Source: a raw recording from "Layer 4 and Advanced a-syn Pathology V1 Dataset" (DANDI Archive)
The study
Alpha-synuclein preformed fibrils, which seed Lewy-like aggregates, were injected into mouse primary visual cortex (V1), and neuronal calcium was imaged there in vivo months later. The collection follows layer 4 activity at 3-6 months and another mouse line at a later stage.

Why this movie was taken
It is one of many runs, here spontaneous activity in a live Scnn1a-Cre:GCaMP8s mouse 3 months after injection. The file does not say whether this mouse got fibrils or was a control. Two-photon imaging shows GCaMP8s, targeted mainly to layer 4 excitatory neurons; it brightens when they fire and does not label aggregates. Left: fluorescence, fixed contrast. Right: the same field as dF/F above each pixel's 30th percentile in this clip, 0% (black) to +124% (white); speckle is noise and embossed edges are tissue motion. Raw rate 10 Hz, 4 frames averaged (0.4 s per movie frame), so faster changes are blurred; 59.6 s excerpt near the end of a 3000-frame run. Frames were rigidly aligned, smoothed and downsized; bleaching is uncorrected. Depth and scale are not recorded; the view may be rotated or mirrored.

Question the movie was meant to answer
What spontaneous activity do the labelled V1 neurons show, and how is it distributed across cells and time?

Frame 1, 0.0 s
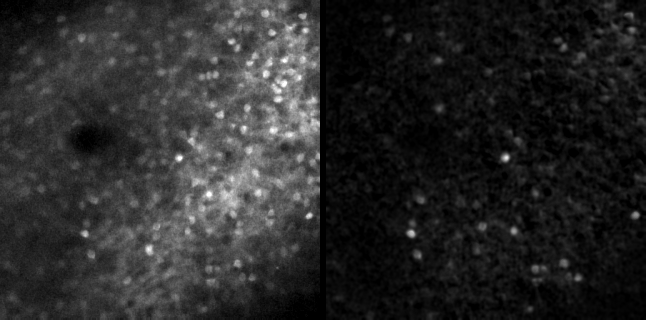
The labelled cells are mainly layer 4 excitatory neurons of V1, which receive visual input from the thalamus, excite one another and pass activity on to the upper layers. When such a neuron spikes, voltage-gated channels admit calcium, which binds GCaMP8s and brightens the soma; pumps and buffers then clear it, so the signal typically outlasts the spikes. Between the somata lies a diffuse glow, the neuropil of labelled dendrites and axons, and the dark, cell-free patch is probably a blood vessel. This run asks how the network fires without an imposed stimulus, the kind of activity that alpha-synuclein pathology might alter; aggregates are not visible, and this animal's treatment is unknown.

At this moment somatic activity is sparse and scattered over a modestly raised background. Roughly twenty somata stand clearly above their own baseline, a few strongly, including one near the centre of the field, while most visible neurons stay quiet. Some active somata show a dimmer centre, consistent with indicator largely excluded from the nucleus. The densely packed neurons that look brightest in raw fluorescence mostly show little dF/F, so their brightness mainly reflects expression, resting calcium or optical access rather than current firing. The neuropil itself sits about 5-10% above its baseline across the field, more among the densely packed cells than around the presumed vessel, which suggests weak input shared by many processes, though it is too small to mean a strong synchronous event. Whether the active cells have just fired or are already decaying cannot be told from one frame.

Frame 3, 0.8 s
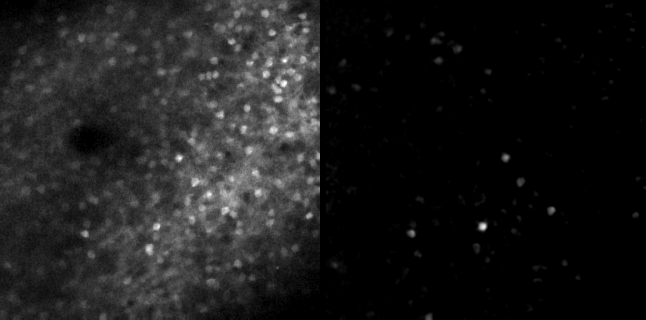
The active set is turning over cell by cell: neurons already lit at the start are clearing calcium while a few others begin to fire. This answers part of the earlier question, since the neuron near the centre dims steadily over 0.8 s, as do the cell toward the lower left and the small group toward the lower right, so these were probably past their peak. Below the central cell, a neuron that was a faint ring becomes the strongest signal within 0.4 s and stays high, suggesting a burst of spikes. Two neurons flanking these cells rise more gradually over both steps, perhaps through continued or later firing. They could share input, but nothing here shows that one drives another.

The diffuse neuropil signal falls at the same time, by roughly 15-20% of its fluorescence across both the densely and the sparsely labelled tissue. A drop this even and this fast fits the end of activity in many fine processes at once, although part of it could be a change in optical brightness. The new cells therefore start firing while the shared background is falling.

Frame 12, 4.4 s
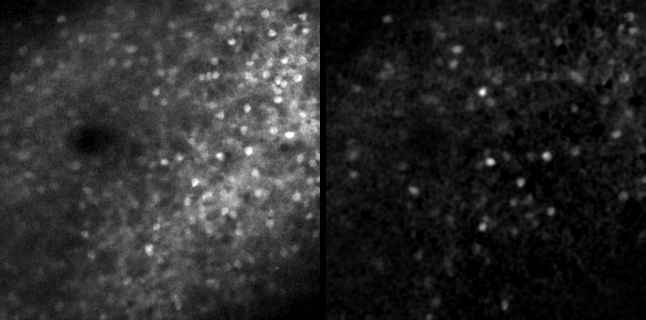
The network moves into a broader but still staggered bout of firing: earlier cells fall silent as others are recruited over several seconds. The central neuron has lost about half its signal by 1.2 s, lingers there until about 2 s and nears baseline only around 2.8 s, while the cell below it stays high until about 3.6 s and then decays. A neuron above the centre switches on around 2.0 s and is still strong now; two near the centre build more slowly, one peaking near 4.0 s. The two neurons flanking the first cells also climb and hold together with the one below centre, so these three are active as a loose group. Because GCaMP8s usually decays within about a second, these plateaus suggest repeated spiking rather than single bursts.

Diffuse dF/F also returns, first patchily, then more widely by 4.0-4.4 s, especially among the densely packed neurons, where some somata remain dark against it. This probably reflects shared input or local activity in neurites without firing in every cell, perhaps with a change in brain state. Dark, edged somata there suggest that tissue motion or a focus shift contributes.

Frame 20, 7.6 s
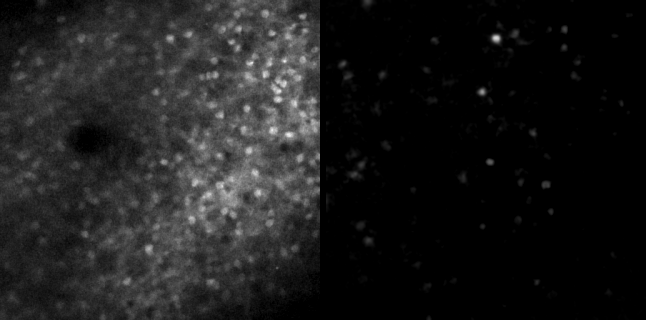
The bout peaks and then winds down: most recruited neurons stop firing and clear calcium, while a few are still active or newly recruited. Diffuse neuropil dF/F is strongest near 5.6 s, when a neuron right of centre and another near the lower edge also brighten. It then falls sharply by 6.4 s, first among the densely packed cells, and is almost gone by 7.6 s. This probably reflects waning shared input or recurrent drive, although embossed edges at 4.8 s and newly visible faint somata at 7.6 s suggest that movement or a focus change exaggerates the swing.

The neuron above centre stays strong until 7.2 s, over five seconds after switching on, before dimming, which fits sustained spiking. Farther up, another neuron rises at 7.2 s and is the strongest by 7.6 s, with the neuropil quiet. Individual cells can therefore fire without an obvious field-wide event.

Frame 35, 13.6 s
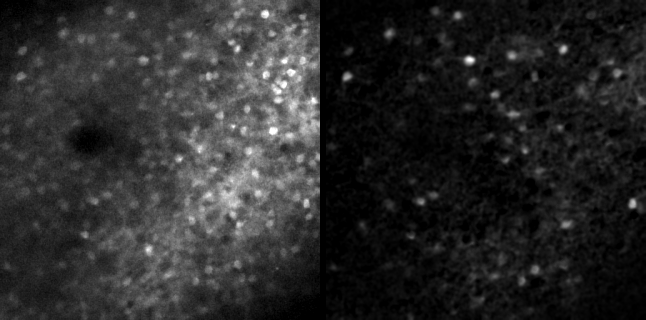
The network falls almost silent and then re-enters a broad active phase with a largely different set of strongly firing neurons. The cells left over from the first bout fade between 7.6 and 10.4 s. The highest of them dims over nearly three seconds, slower than usual GCaMP8s clearance, so its firing probably tapered off. A few weak somata appear at 9.6 s, including a pair among the densely packed cells, but spread no further; by 11.6 s hardly any cell stands above baseline.

By 12.8 s somata across the field and the neuropil rise together, and by 13.6 s several of these neurons are stronger and more have joined. This resembles spontaneous cortical shifts between quiet and active states, perhaps driven by thalamic or recurrent input, arousal or movement. Many somata stay dark within the brighter neuropil, so shared drive probably brings only some cells to spiking, though a focus change could deepen that contrast.

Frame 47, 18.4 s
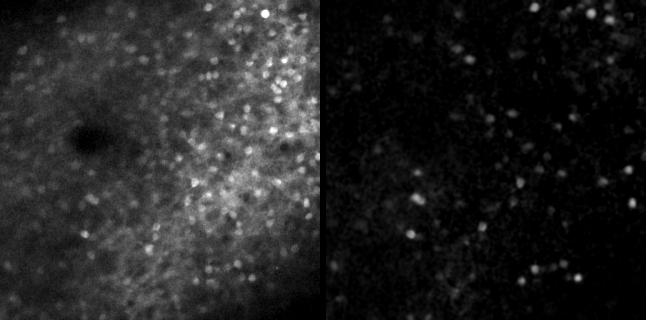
The active phase continues as a relay of overlapping cell groups, and its shared background fades before its somata do. Many upper-field neurons lit at 13.6 s dim within 0.8 s, consistent with a brief burst followed by calcium clearance, while one strong cell there declines slowly and is still visible at 18.4 s, so it probably kept firing. Near the lower edge, a cluster builds from 14.4 s, is strongest around 16.0-16.8 s, then weakens. Two neighbours among the densely packed cells switch on together by 15.2 s and fade in parallel, which suggests common input but does not show a connection. The neuron near the right edge dips and fires strongly again by 16.0 s.

Neuropil dF/F ebbs, briefly returns at 16.8 s and is nearly gone by 18.4 s, although movement may contribute to such rapid swings. Even then, several somata brighten anew, notably toward the lower left and below centre. Spiking in these cells therefore does not require strong diffuse activity, as already seen at 7.6 s.

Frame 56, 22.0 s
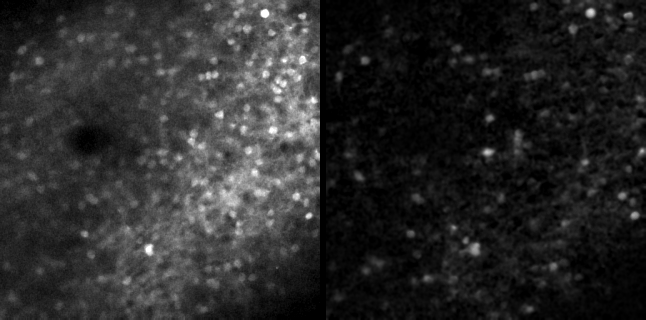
The network slips into a second brief lull and then starts another active phase, again with a partly different set of neurons. Most cells firing at 18.4 s, including the cluster near the lower edge, clear their calcium by 20.0 s, when the neuropil is also near baseline. The lower-left neurons weaken to 20.0 s too, but rebound by 20.8 s before fading again, so they paused and fired once more rather than simply tapering off. One neuron near the top edge does the opposite, strengthening through 19.6-20.0 s while the rest quieten, a clear case of firing out of step with the population.

By 20.8 s a neuron above centre and a short row of upper-field neighbours have brightened. Another cell near the centre, and one in the lower field, then build until 22.0 s, suggesting continued spiking. Near the right edge, activity passes from one soma to its neighbour, though this need not mean one drives the other. Neuropil dF/F returns among the densely packed cells, strongest at 22.0 s, probably reflecting renewed shared input, with movement perhaps adding to it.

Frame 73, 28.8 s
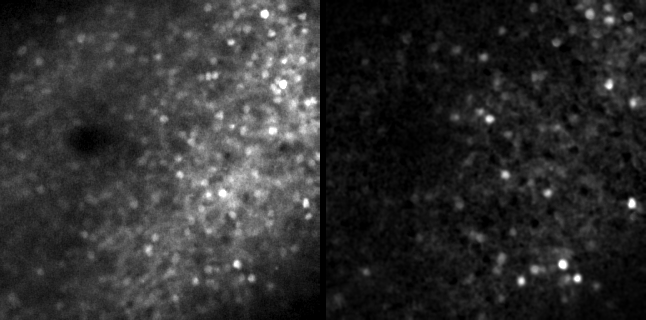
The active phase that began near 22 s continues as a long one, with the shared background surging and dipping over firing that shifts between cell groups. The cells near the centre fade, but the neuropil is still rising until 23.2 s and only partly ebbs by 23.6-24.4 s. It then jumps within 0.4 s and stays high through 24.8-26.0 s, again at 26.8 s, and once more by 28.8 s, probably as common or recurrent input renews; the dips between are short.

Through these swings a small group near the lower edge, largely the cluster that fired together around 16 s, becomes strongly active again. One neuron, weakly lit until about 23 s, is strong by 24.4 s, and three others nearby are bright by 25.6 s, several saturating the display. Three of the four remain strong at 28.8 s, while the fourth declines from 27.6 s. These plateaus outlast usual GCaMP8s decay and do not follow the background up and down, so they probably reflect repeated spiking, perhaps sustained by local recurrent or selective input, though with individual stopping times.

Upper-field neurons fire more briefly, with several bright by 26.4 s and fading by 27.6-28.8 s. New somata near the centre and toward the upper right then brighten.

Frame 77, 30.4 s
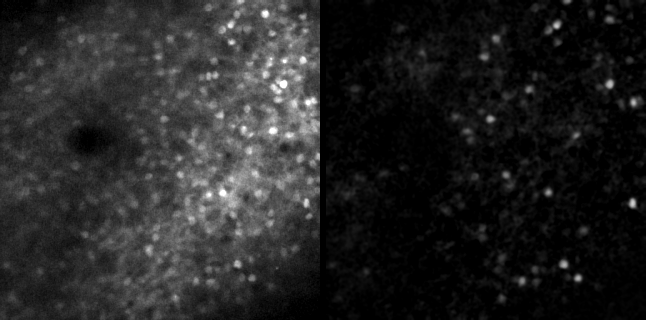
The shared drive first climbs to its strongest level so far, at 29.2 s, and then collapses within about a second, dropping the network back to scattered firing. At the peak the neuropil is raised across the whole field, most among the densely packed cells, and more somata are lit than at any earlier moment, which suggests input or recurrent excitation reaching many neurons at once. It ebbs from 29.6 s and is mostly gone by 30.4 s; movement or a focus change may exaggerate the drop. The lower-edge neurons finally dim together, gradually over more than a second, which fits firing that tapers off as calcium is cleared. The neuron right of centre peaks around 29.2-29.6 s before declining, while the right-edge cell outlasts most others.

Meanwhile, upper-field neurons are recruited against the falling background: one above centre from 29.6 s and a close pair near the top edge, strongest at 30.4 s. At 29.6 s a small bright spot among the densely packed cells has a thin line trailing from it, probably calcium in a neurite, which would show directly that active processes contribute to the diffuse signal. The line soon fades, while the spot lasts longer.

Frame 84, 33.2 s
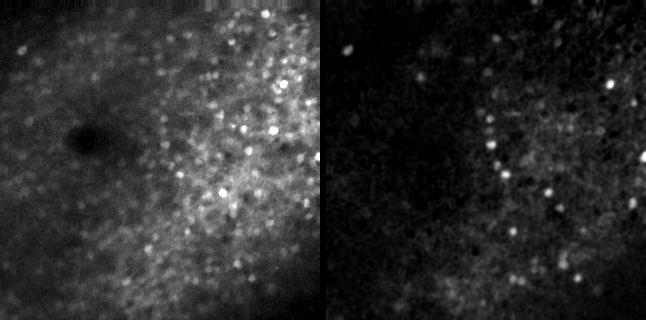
The network passes through another brief lull and re-enters an active phase, this time with several somata firing before the shared background rises. By 31.2 s neuropil dF/F is close to absent and only a few neurons stay weakly lit. By 32.0 s, with the background still dark, a neuron below centre, one near the lower edge, one above centre and one among the densely packed cells are strong. The lower-edge cell had been fading, so its earlier dimming was a pause rather than the end of its firing.

Diffuse signal then returns in patches right of centre at 32.4 s and spreads by 33.2 s. These early cells may simply be more excitable, or may add to recurrent drive, but their lead does not show that they trigger the bout. The above-centre cell fades as neurons below it brighten, and an isolated neuron toward the upper left builds from 32.4 s. Tissue motion at 33.2 s may exaggerate the last neuropil rise. A right-edge cell brightens in two steps from 32.8 s to a near-saturated, soma-shaped signal; firing is likely, though its size during the motion is uncertain.

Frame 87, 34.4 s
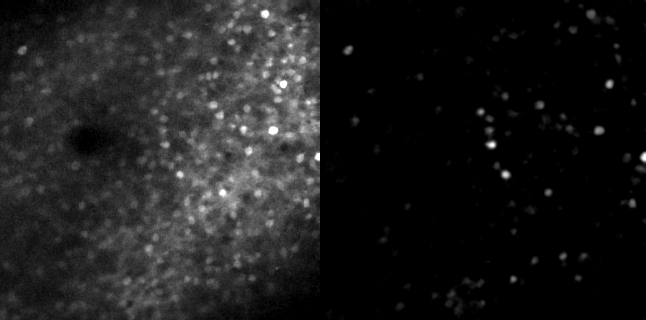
The shared drive ebbs again within about a second, but a subset of neurons keeps firing. Neuropil dF/F is still widespread at 33.6 s, thins by 34.0 s, where it lingers right of centre and near the lower edge, and is almost gone at 34.4 s. The tissue has already settled by 34.0 s, so motion does not explain the last step, in which the background falls by about 15% in similar proportion in densely and sparsely labelled tissue while the contrast of the somata is largely kept. That pattern fits a pause in activity across many processes, although some overall change in brightness cannot be excluded.

Two strong neurons near the centre hold their signal throughout, as does the isolated upper-left cell, which suggests continued spiking. A neuron in the lower field instead fades over 0.8 s, consistent with a brief burst followed by calcium clearance. One among the densely packed cells gains on its surroundings as the background falls, while a few lower-edge cells brighten at 34.0 s and then weaken, so firing times remain individual. The right-edge cell stays bright after the motion subsides, which supports real firing.

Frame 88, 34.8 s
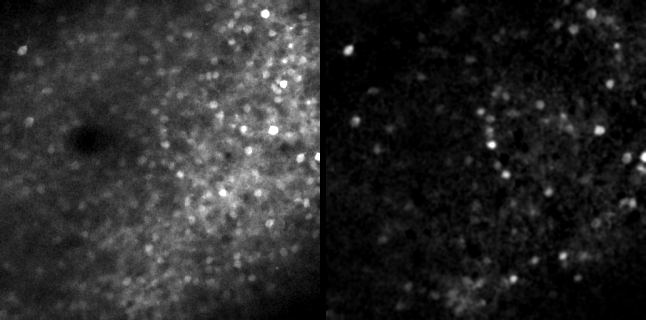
The shared drive starts to return after only a brief dip, adding to cells that were already firing rather than replacing them. Neuropil dF/F reappears within 0.4 s as a weak haze across much of the field, clearest among the densely packed cells and near the lower edge. Some somata stay dark within it, so many labelled neurons probably receive input without spiking much.

The isolated upper-left neuron and another below it brighten, as do two lower-edge cells, two neighbours of the right-edge cell and the strong neuron among the densely packed cells. Nearby, a soma emerges as a faint ring, consistent with cytoplasmic GCaMP8s around a darker nucleus. Of the two strong neurons near the centre, the upper holds while the lower dims slightly, and several upper-field cells also weaken, so the rise is not uniform. That mixture argues against a simple global brightness change, though a small focus shift could contribute to the haze.

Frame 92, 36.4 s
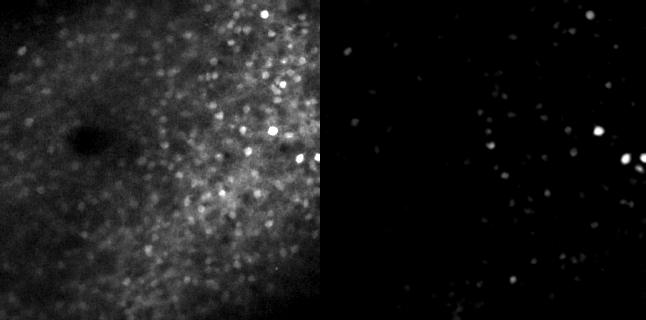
The returning shared drive proves short-lived, and firing narrows to a few neurons near the right edge. Neuropil dF/F strengthens slightly at 35.2 s, then fades first in the sparsely labelled tissue around the presumed vessel. It lingers in patches among the densely packed cells until 36.0 s and is essentially gone by 36.4 s. This probably reflects waning common input, although the somata also look crisper and the whole field dimmer, so a small focus change may deepen the drop.

The strong neuron among the densely packed cells climbs by 35.2 s and stays high. The faint ring-like soma beside the right-edge cell rises over about 0.8 s to match it, suggesting repeated spiking as the background ebbs. Their strongest signals saturate the display, so their exact peaks are hidden. A smaller neighbour below weakens after 35.6 s. The upper-left neuron, the central pair and the lower-edge cells fade gradually, consistent with tapering firing and calcium clearance, leaving many dim somata.

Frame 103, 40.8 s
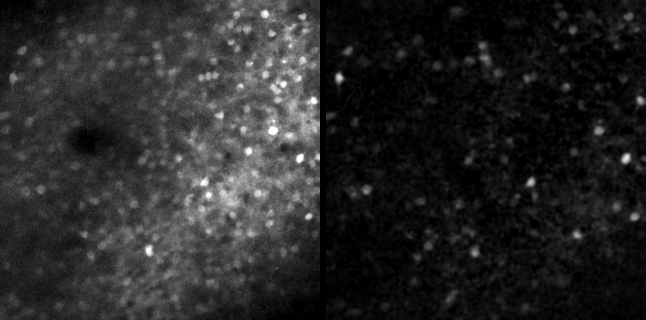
The network first falls into its deepest recent lull, then re-enters a weak, widespread active phase. By 37.2 s the neuropil is about 20% below its usual level and the only strong firing left is in a few neurons near the right edge. At 37.6 s the background recovers within a single 0.4 s step and scattered somata appear across the field, and both persist. In other mouse studies, movement and arousal raise V1 activity and could start such a phase, but behaviour is not recorded here. The cells and the vessel keep their places through the step, so a lasting displacement of the tissue does not explain it.

A neuron near the far-left edge, only a faint soma at 37.2 s, brightens over 37.6-38.0 s together with thin processes at opposite ends, while cells around it keep their shape. This looks like calcium filling a firing neuron and its proximal dendrites, although a slight focus change could help reveal them. One neuron among the densely packed cells builds from 38.4 to 40.8 s, while others toward the lower right rise and hold. Meanwhile the strong neuron above the right-edge group dims, and the outermost member falls to about half by 39.2 s and a quarter by 40.8 s, consistent with firing that tapers as calcium clears. Its inner neighbour stays strong, suggesting continued spiking. Another lower-left soma brightens only by 40.8 s, so recruitment remains staggered.

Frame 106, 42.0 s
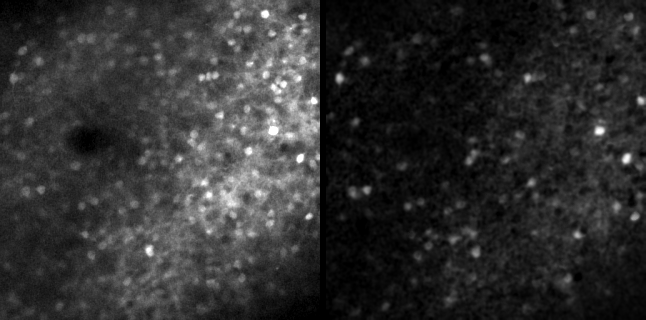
The weak active phase gains a stronger shared component, but only in part of the field, while individual neurons keep their own timing. Neuropil dF/F thickens first as a patch among the densely packed cells toward the lower right by 41.2 s, then spreads through most of the densely labelled tissue at 42.0 s, leaving the sparsely labelled side much darker. More labelled neurites there would report common input more strongly, so this need not mean that the input itself is local. A dark-bright edge near the lower right suggests that slight motion adds to the last step.

The neuron above the right-edge group climbs steadily from 40.8 s, before the broad neuropil rise, suggesting renewed or accelerating firing, while the cell below it stays strong. One of three abutting upper-field neurons brightens by 41.2 s, its neighbours only weakly, so even touching cells differ in recruitment. The densely packed neuron that had built until 40.8 s instead fades as the background rises, consistent with spiking ending and calcium clearing.

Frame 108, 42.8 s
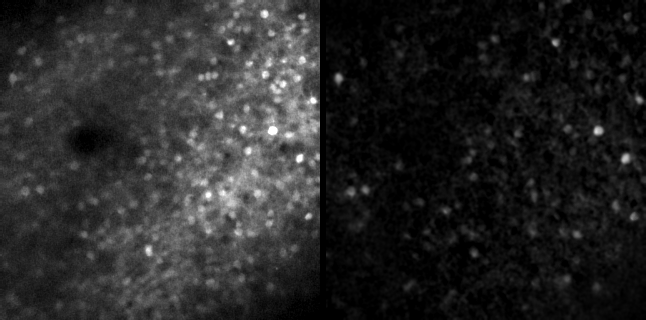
The shared drive ebbs again, roughly halving within 0.8 s, and leaves a small set of neurons with persistent calcium. Neuropil dF/F is still widespread among the densely packed cells at 42.4 s, then drops sharply by 42.8 s, where a fainter haze remains, probably as common input wanes. Embossed edges at 42.4 s show tissue motion, so a shift in focus may exaggerate the drop.

The two strongest neurons near the right edge dim by about a quarter as their near-saturated signals come down into the display range, so they probably keep spiking at a lower rate or have only just stopped. The lit member of the three abutting upper-field neurons fades over both steps, consistent with calcium clearance after a short burst. An upper-field neuron switches on at 42.4 s and is weaker but still lit after the embossing disappears, making firing likelier than a motion artefact. A fainter soma beside the strong neuron also emerges, so recruitment continues even as the background falls.

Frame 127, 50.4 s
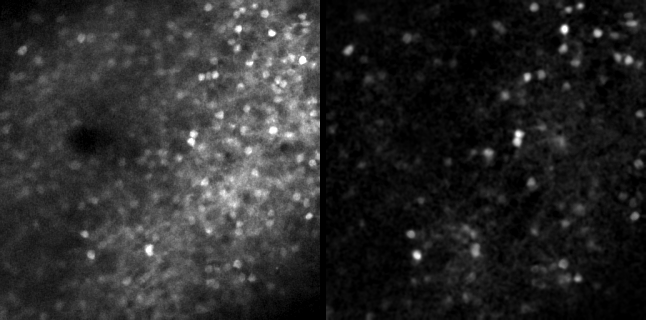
The network runs down into another lull and then hands activity to a largely new set of neurons, whose firing mostly builds ahead of the shared background. The two strong right-edge neurons fade gradually from 42.8 s to a weak signal by 46.4 s, slower than usual GCaMP8s clearance, so their firing probably tapered off. A cell below the vessel side of centre fires anew during this lull, strongest near 44.8 s, while tissue motion comes and goes until about 46 s.

A neuron toward the upper right is bright by 46.0 s and saturated by 47.6 s. Two close neighbours follow, and the nearer one brightens together with a thin process, probably a dendrite, so calcium rises in its neurite as well as its soma. A lower-left group joins by 48.0 s. The neuropil stays weak apart from one brief field-wide flash at 47.6 s, lasting about 0.4 s. Two touching neurons near the centre then rise steeply by 49.2 s, the lower slightly ahead, and stay strong as neuropil dF/F modestly returns; shared input or mutual excitation could explain the pairing. In the abutting upper-field trio, the outer two brighten while the middle one stays quiet, so proximity alone does not determine recruitment. By 50.4 s the upper-right pair is dimming as another neuron nearby strengthens, continuing the relay.

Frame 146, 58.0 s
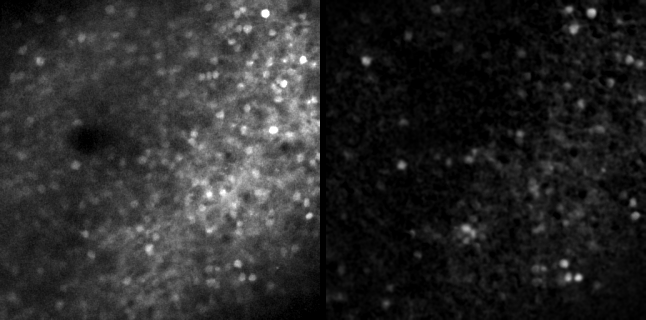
The network hands activity from the centre to the lower-edge group, which fires together for the third time, while the shared drive returns in modest waves. The touching central pair stays strong through 52.8 s, though the lower cell weakens first, then both fade to a faint trace by 56.8 s. Common input could have recruited them together, but they do not stop together. The lower-left neurons also fade over several seconds, and the saturated upper-right cell is faint by 52.8 s.

The lower-edge cells do the opposite: they build from about 50 s, are strong by 52 s and hold until 56.8 s before weakening, which suggests repeated spiking. They are members of the cluster active around 16 s and again at 24-30 s, so they probably share input or connections, although one earlier member stays nearly silent this time. A neuron near the top edge is similarly persistent from about 53.6 s, while one above the densely packed cells brightens by 54.4 s and declines gradually.

Neuropil dF/F is low at 52.8 s, rises at 54.4 s, ebbs, and returns more strongly by 56.8 s. Embossing then shows tissue motion, so this last rise is uncertain evidence of input. Two isolated neurons on the sparsely labelled side switch on between 56.8 and 58.0 s, so recruitment there continues.

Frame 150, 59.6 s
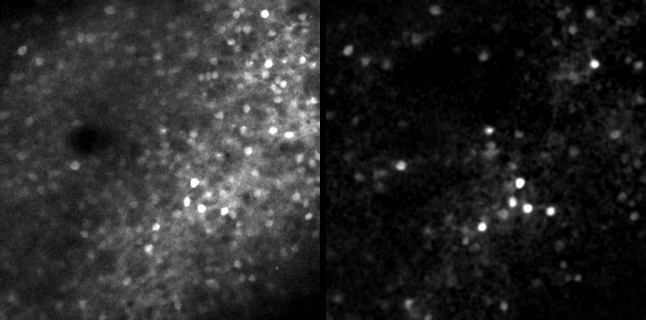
The network ends the clip by recruiting a compact group of neurons among the densely packed cells, and the group stays strong while the shared background falls. Two neurons switch on fully by 58.4 s, during a modest diffuse rise, with a third half-lit; by 58.8 s all five strong members have risen, and one climbs further until 59.6 s. They are saturated or nearly so, suggesting bursts or repeated spiking. The background thins as the later members join, so strong local firing is not simply tracking field-wide drive, although shared input may have helped start it. Three of the five are the neurons that fired together from 0.4 to about 7 s, and a fourth was weakly lit then, so this is a partial return of an earlier coactive set. Common input or recurrent excitation among neighbours could align them; 0.4 s frames cannot show who leads.

Recruitment is not purely local: a distant upper-right neuron and one above the group also brighten by 58.8 s and persist. The older lower-edge cluster fades gradually, consistent with firing ending and calcium clearing. On the sparsely labelled side, one upper-left neuron dims as its neighbour brightens, supporting continued recruitment there.

Neuropil dF/F is lowest near 59.2 s and returns faintly around the group at 59.6 s, perhaps reflecting its own active neurites or out-of-focus soma signal.

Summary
Layer 4 excitatory neurons combine thalamic and recurrent input. Their spikes admit calcium, which brightens GCaMP8s until it is cleared; labelled dendrites and axons form the neuropil glow. Sparse firing over a modest diffuse signal at 0 s gave way to a staggered bout that built from about 2 s, peaked in the neuropil near 5.6 s and ended by about 10 s. After near-silence at 11.6 s, a broader active phase began at 12.4-12.8 s with largely different strong cells and lasted until about 18.4 s. A lull at 20 s was followed by a long active phase from about 22 to 30 s, with short dips, whose shared background reached the clip's maximum at 29.2 s. Shorter bouts followed near 33 and 35 s. After a deep lull at 37 s, weak widespread activity returned at 37.6 s and its shared background peaked at 42 s. Later activity passed among the upper-right and central neurons (46-53 s), a lower-edge cluster (50-57 s) and a compact five-cell group (58.4-59.6 s). That cluster had also fired around 16 s and 24-30 s, and three of the five cells had fired together at 0.4-7 s.

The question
Partly answered. The neurons show sparse, staggered somatic activity throughout the clip, grouped into bouts with changing membership rather than one synchronous rhythm. The neuropil is different: it rises and falls almost as one across the field (mean correlation between regions about 0.8), with similar swings in two other spontaneous runs of unstated treatment. In layer 2/3 of V1, neuropil fluctuations are likewise more coherent than those of cells (PMC5519560). At 18.4 s many scattered somata are lit over weak neuropil; at 33.2 and 42.0 s diffuse signal accompanies a minority of strong cells; at 59.6 s a compact group dominates. From the first bout to the second the active cells overlap only about as much as chance predicts, while later phases share more. Uneven labelling and optical access prevent a fair regional comparison. Motion, 0.4 s averaging and a clip-based baseline, which hides signal during lulls, limit counts, order and spike rates. One animal of unknown treatment says nothing about an alpha-synuclein effect.

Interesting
1. Somatic firing and neuropil signal separate: cells stay active as neuropil fades (7.6, 18.4 s) and some rise before it (32.0 s). Neuropil may report shared input that is neither necessary nor sufficient for spiking. Moderate confidence: diffuse brightness changes more than the fine tissue texture, which argues against a pure gain change, but focus or optical changes may contribute. Test with three-dimensional motion correction and separate labelling of thalamic axons and somata.

2. Some neurons stay bright for several seconds, such as the one above centre (2.0-7.2 s). Repeated spiking is likely; slow calcium clearance, possibly altered in diseased cells, is an alternative. Moderate confidence in persistence, low in any disease link. Test with targeted electrical recording during imaging, then compare fibril and control mice with aggregates stained.

3. Local groups partly recur. Three members of the five-cell group rose and fell together in the first bout (correlations near 0.9, above 99% of all cell pairs), with a fourth weakly lit; two were clearly lit near 18 s. The lower-edge cluster fired in three separate phases, also with incomplete membership. Recurrent ensembles are possible, as in layer 2/3 of visual cortex, where some last weeks (PMC8376248), but shared input or similar tuning would look the same. Moderate confidence in recurrence, low in mechanism. Test across all 3000 frames against time-shuffled data, then stimulate single members optically.

